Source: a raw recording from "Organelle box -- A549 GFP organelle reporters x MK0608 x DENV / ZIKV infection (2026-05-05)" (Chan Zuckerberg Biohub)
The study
Live human A549 lung adenocarcinoma cells, each well with one GFP organelle marker and one mCherry virus reporter, are filmed with or without dengue or Zika virus, and with MK-0608 (an inhibitor of viral genome replication) or its solvent DMSO.

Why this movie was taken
It is one of 16 fields of well F2, the uninfected, DMSO control for the Zika-infected (F4) and uninfected MK-0608 (F3) wells. Top left: GFP-TOMM20 (mitochondrial outer membrane), maximum projection that may not span the whole cell depth. Top right: label-free phase, one plane. Bottom left: mCherry pAL17, a ZIKV translocation sensor; from general knowledge, such sensors are anchored in the endoplasmic reticulum and enter the nucleus once cut by viral protease. Bottom right: merge, GFP green, mCherry magenta. Spinning-disk confocal, 0.353 µm per pixel; fluorescence reduced in size, gamma 0.7, fixed contrast, brightest parts may saturate. Four frames, at 0, 6, 12 and 18 h after the first; cells can move, divide or detach unseen between them. No correction for bleaching, drift or focus. Fields may overlap and are not independent replicates.

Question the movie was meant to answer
Without virus or drug, what do the cells, their mitochondria and the sensor's brightness and location do over 18 h, if anything?

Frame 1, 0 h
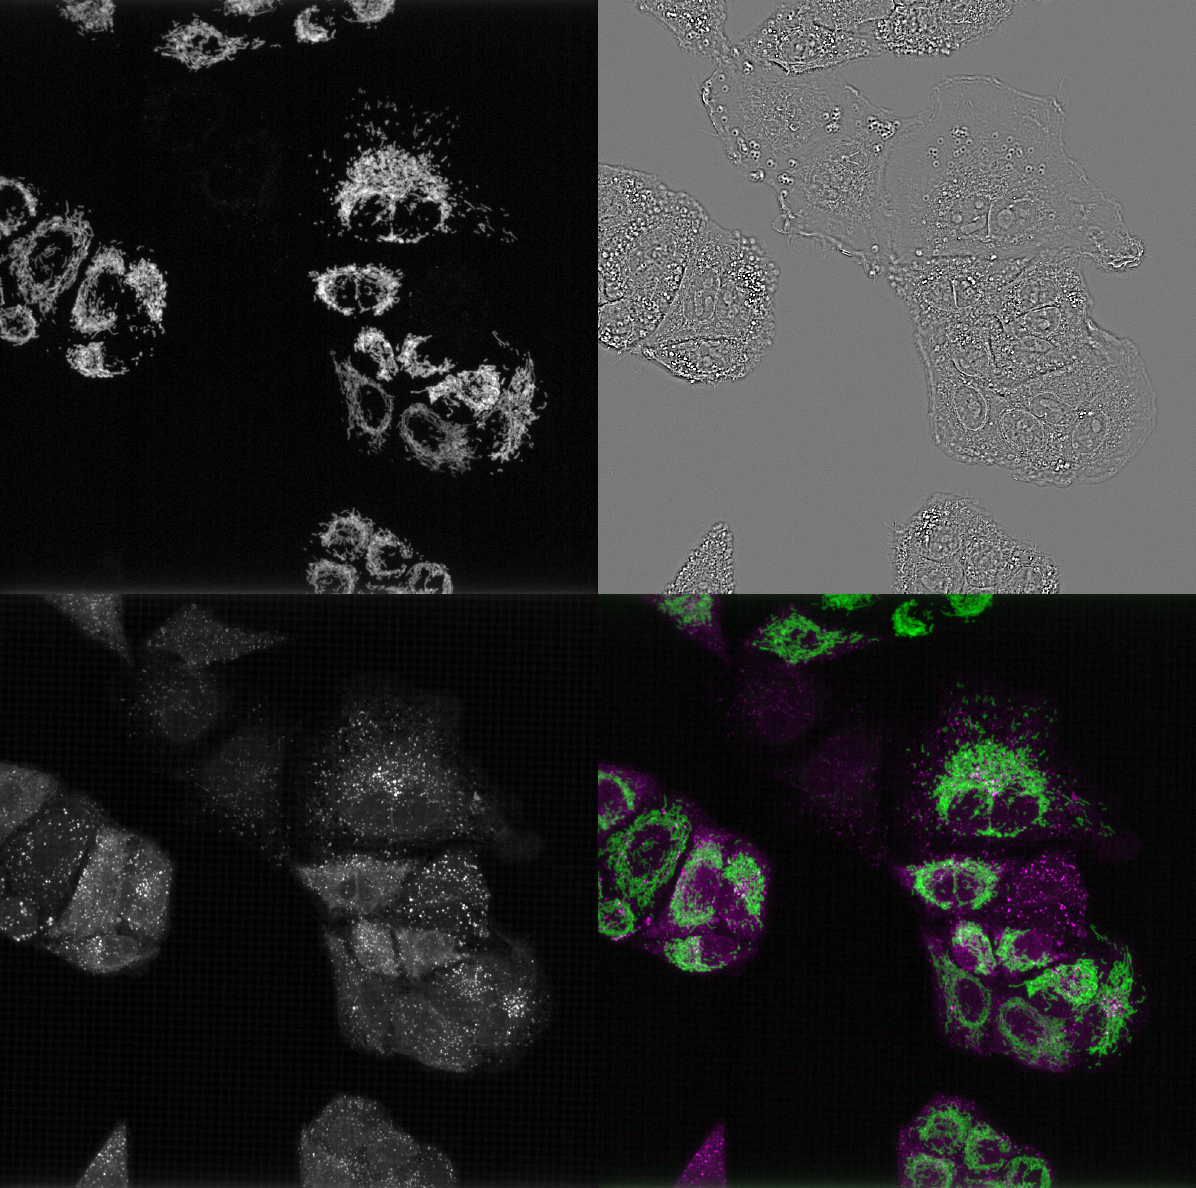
These A549 cells are growing as small epithelial islands, and with neither virus nor drug they show the baseline against which infection must be judged. TOMM20 sits in the mitochondrial outer membrane, so its GFP tag traces a network that fusion, fission and microtubule transport continually remodel. The pAL17 sensor should stay tethered to the ER unless viral protease cuts it and frees mCherry to enter the nucleus; a related dengue reporter works this way [PMC12336820]. With no protease here, any change over 18 h must come from the cells themselves or from imaging.

The cells look attached and healthy, with spread margins and close contacts within islands. Most mitochondria form filamentous networks around the nuclei. In one broad, apparently binucleate cell they crowd to one side of the nuclei, with short, separate pieces reaching into the thin lamella. Several well-spread cells have almost no GFP, so they probably express little tagged TOMM20 rather than lack mitochondria.

The sensor varies between neighbours and appears as diffuse signal plus puncta, perhaps lysosomes, where mCherry resists acid quenching [PMC3931630], or aggregates. In the binucleate cell the nuclei are dimmer than the nearby cytoplasm, as expected of uncut sensor. In two dim, pale cells the nuclear area is nearly twice as bright as the thin cytoplasm around it. Signal over a nucleus alone therefore does not prove cleavage: uncut sensor above or below it in the thickest part of the cell, or leaky background, could contribute.

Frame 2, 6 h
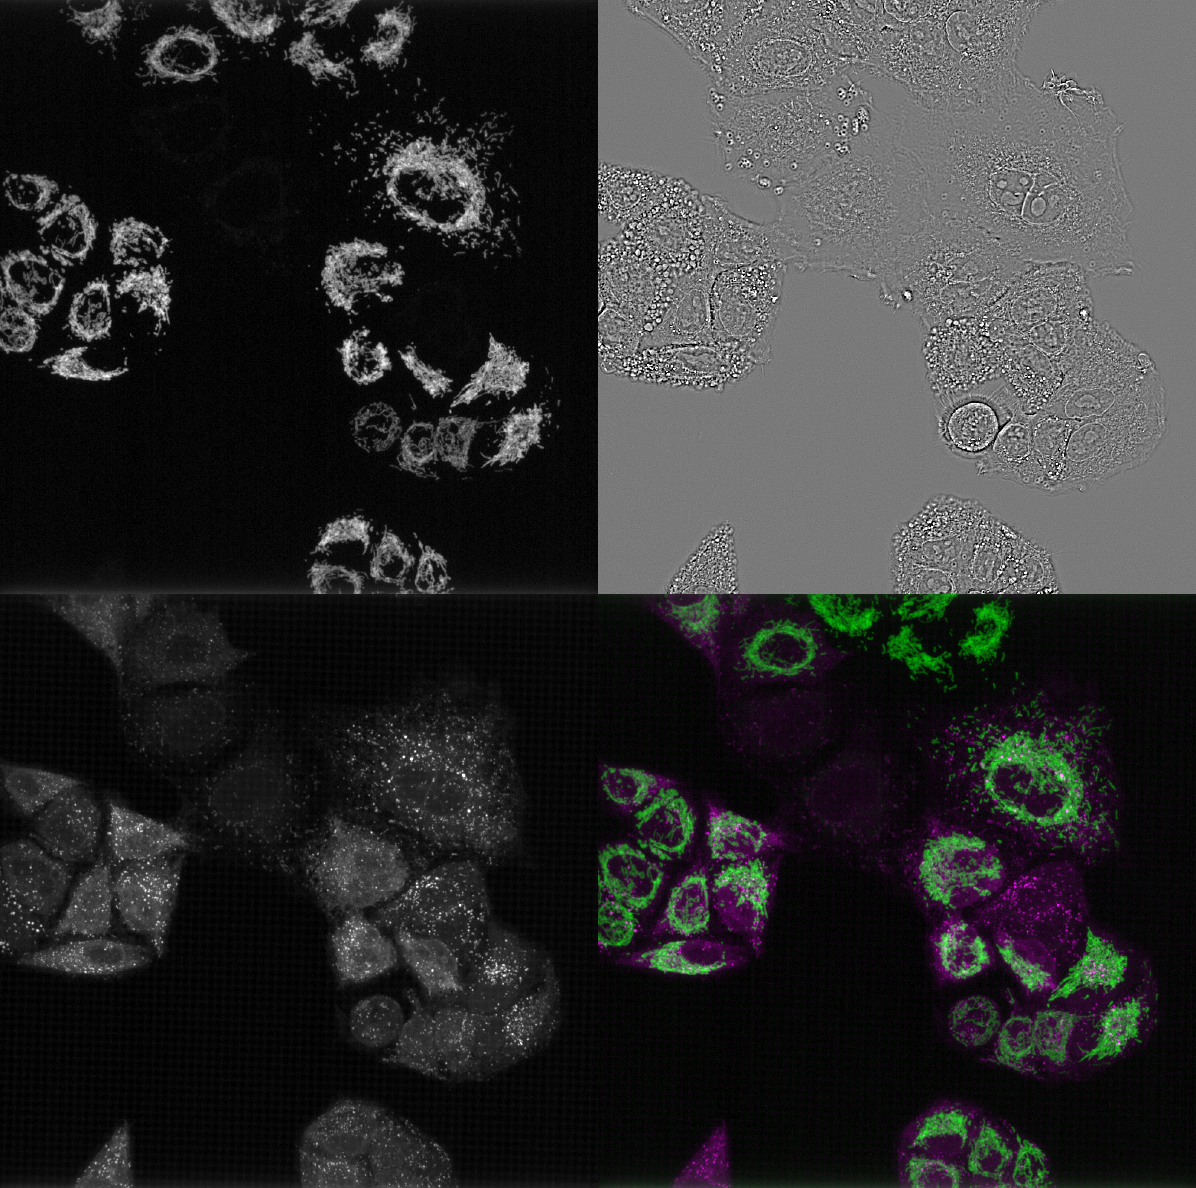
The uninfected cells keep growing, spreading and probably dividing. In the lower island, one dimly TOMM20-labelled cell has rounded into a sphere about 18 µm across, losing its flat margins while keeping a smooth outline and mitochondria spread through its interior; dividing HeLa cells likewise keep mitochondria fairly evenly distributed [PMC4228054]. With no blebbing or fragmentation, this fits mitosis better than death, although one frame cannot rule out detachment. Its equally dim neighbour at 0 h now appears as two smaller, adjoining dim cells, probably daughters that shared its tagged mitochondria. In the left-hand island, one large, sensor-dim cell likewise seems replaced by two with the same dim sensor, which suggests another unseen division.

The cells now cover about 61% of the field, up from 53%. The left-hand island has met the pale cells, which already touched the binucleate cell and its neighbours at 0 h. The binucleate cell's nuclei have moved about 16 µm, and its mitochondria have shifted from one side to surround both nuclei, probably by microtubule-based transport, while short pieces still reach into its lamella.

The sensor remains uneven and punctate. The pale cells' nuclear areas are still brighter than their thin cytoplasm but no brighter than at 0 h, so there is no convincing nuclear accumulation, as expected without viral protease.

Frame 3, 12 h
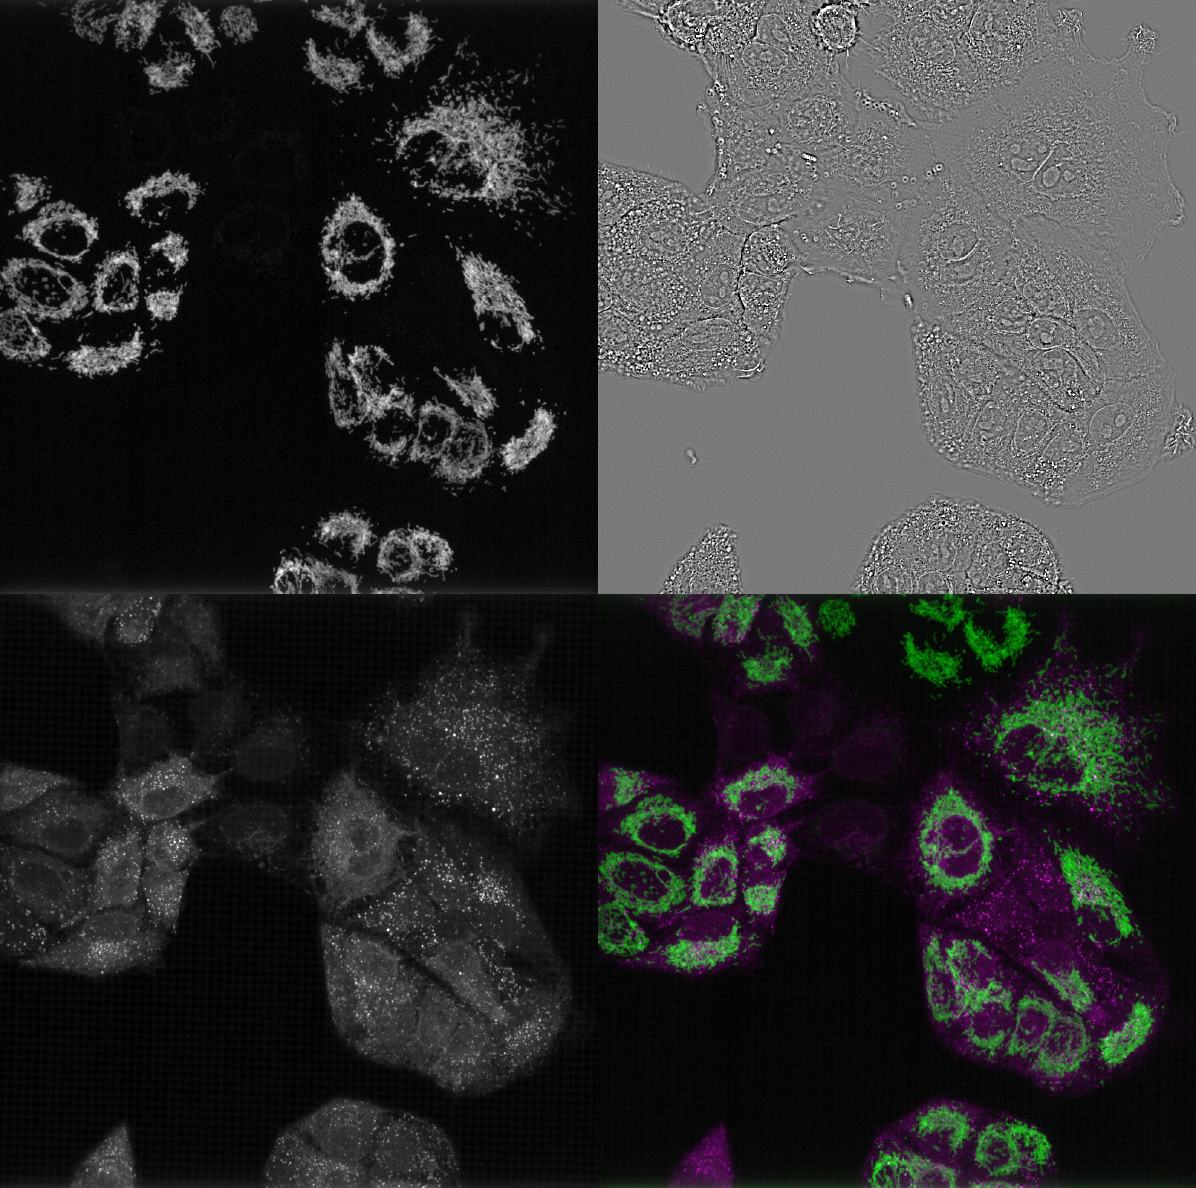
The uninfected cells are still cycling, so the earlier mitosis reading gains support. The rounded cell in the lower island is gone and flat, attached cells with filamentous mitochondria occupy its place. That corner now has five nuclei where four cells lay at 6 h, so the rounded cell or its neighbour probably divided, though I cannot assign daughters. Two pale cells between the islands have become four smaller ones, one cell at the left island's edge appears replaced by two small neighbours, each with a compact mitochondrial cluster, and a broad cell near the top has given way to two with smaller nuclei. All fit unseen divisions. A newly rounded cell near the top, with mitochondria spread through it, is probably entering or in mitosis; a neighbour cut by the field edge also looks drawn-in and refractile, so it may be rounding too.

The binucleate cell has not divided. It has extended new protrusions, and its mitochondria again lie mainly to one side, with longer strands reaching outward; their even 6 h arrangement around the nuclei was therefore transient. Such redistribution probably follows microtubule organisation as the cell changes shape.

The sensor stays uneven between cells, with no clear nuclear accumulation. Its brightest puncta are about a fifth dimmer than at 0 h while average brightness across the cells is unchanged, which bleaching, focus or turnover of the puncta could each explain. Growth and mitochondrial rearrangement thus occur here without a cleavage-like response.

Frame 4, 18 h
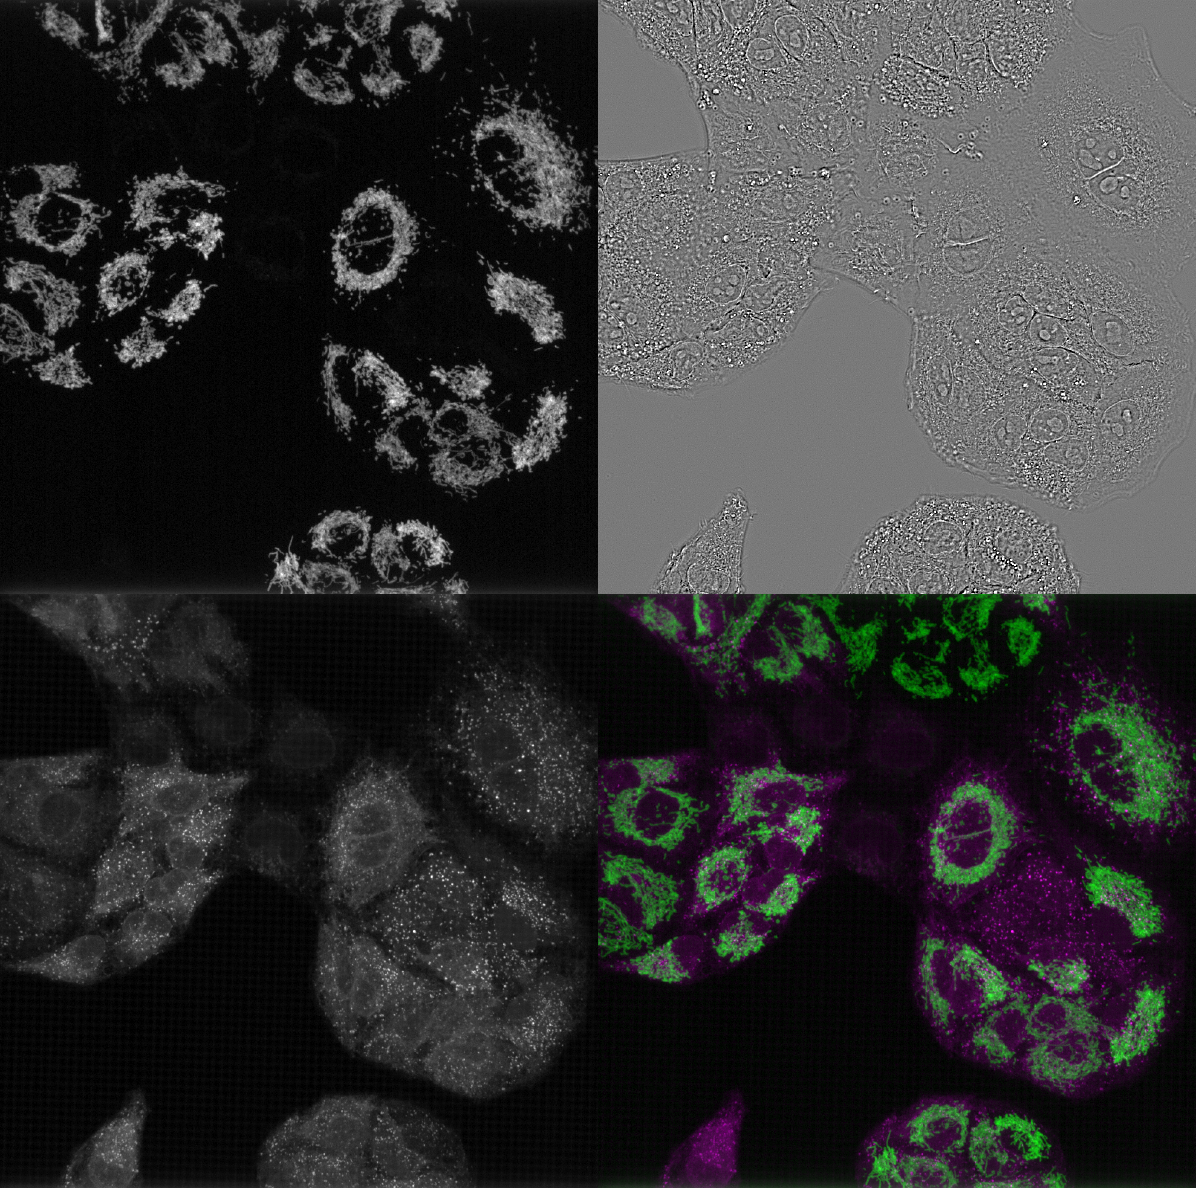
The uninfected cells still look attached and viable, now covering about three quarters of the field, and none is clearly rounded. The rounded cell near the top has given way to flat cells with filamentous mitochondria, which fits completed mitosis over death, though I cannot assign daughters. At the left island's free edge, one elongated cell appears replaced by two smaller ones, each with its own nucleus and mitochondrial cluster, probably another unseen division. Neighbouring islands have narrowed the gap at the upper left by about a third.

The large binucleate cell has migrated outward, its nuclei moving about 22 µm. Its mitochondria remain strongly one-sided, about as much as at 12 h, massed on the leading side with only a thin rim behind the nuclei. This fits a network that follows the cell's direction of movement, though cause is not shown. A second undivided cell keeps a mitochondrial ring with a strand crossing the middle; in phase this lies between two nuclear profiles, and the sensor also brightens along the line, as expected if ER lies there. The cell is probably also binucleate or has a cleft nucleus.

The sensor remains punctate and uneven, and several nuclei are darker than their cytoplasm. Its brightest puncta are now about a quarter dimmer than at 0 h, without a rise over the nuclei. Over the four frames, these cells therefore grow and remodel without lasting mitochondrial collapse or a cleavage-like response.

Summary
In these uninfected A549 cells, growth, migration and the cytoskeleton reshape the mitochondrial network, while the uncut sensor should stay tethered to the ER. Cells cover about 53% of the field at 0 h and 75% at 18 h. At 0 h mitochondria are mainly perinuclear and filamentous. By 6 h the left-hand island has met the pale cells and one lower-island cell has rounded, its mitochondria dispersed through it; beside it, two small dim cells are probably new daughters. By 12 h flat cells occupy its place, with one more nucleus in that corner; two pale cells have become four, single cells at the left island's edge and near the top have each become two, and another cell near the top has rounded. By 18 h that cell too has given way to flat cells, and another left-island edge cell has become two. Divisions are therefore likely, though none was seen from start to finish.

The large binucleate cell stays undivided while moving outward. Its mitochondria lie mainly to one side at 0, 12 and 18 h and surround both nuclei more evenly only at 6 h, probably following microtubules as its shape and direction change.

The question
The movie answers this partly. Cells spread, migrate and probably divide. Mitochondria rearrange but remain largely filamentous in all four frames, with short peripheral pieces in the large cell from the start. The sensor's average brightness across the cells hardly changes, but its brightest puncta dim by about a quarter over 18 h, and mitochondrial GFP dims by about a seventh. Both also dim in three other fields of this well, so the fading belongs to the baseline; bleaching, focus or turnover could cause it. The sensor shows no progressive nuclear accumulation. Several nuclei are darker than their cytoplasm from 0 h on; most pale cells look brighter over the nucleus, but only faintly and without a sustained rise. In a Zika-infected field of the same experiment many nuclei become the brightest part of the cell, so such a response would have been recognisable. Six-hour gaps hide division, death and brief sensor changes, and one field of one control well cannot by itself show any virus or drug effect.

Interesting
First, the two reporters vary independently. The pale cells are dim for both, a lower-island cell and the lone cell at the bottom have sensor but almost no TOMM20, and some top cells have bright TOMM20 with no sensor above background. Silencing or mixed integration could explain this. I am confident of the pattern, not its cause; cell sorting, regrowth and copy-number measurement would test it. Sensor-negative cells could not report infection.

Second, a mitochondrial strand divides the ring in a probable second binucleate cell at 0, 12 and 18 h, and at 18 h the sensor brightens along the same line. Mitochondria and ER may be held together between its nuclei. I am moderately sure; nuclear dye, tubulin labelling and z-stacks would distinguish this from a nuclear cleft.

Third, large round vesicles at the pale cells' edges and granules in the left island look less prominent by 18 h. Lipid droplets, lamellar bodies or endosomes could be turning over. I am unsure, because this is judged by eye from one phase plane; organelle dyes with focus stacks would test it.

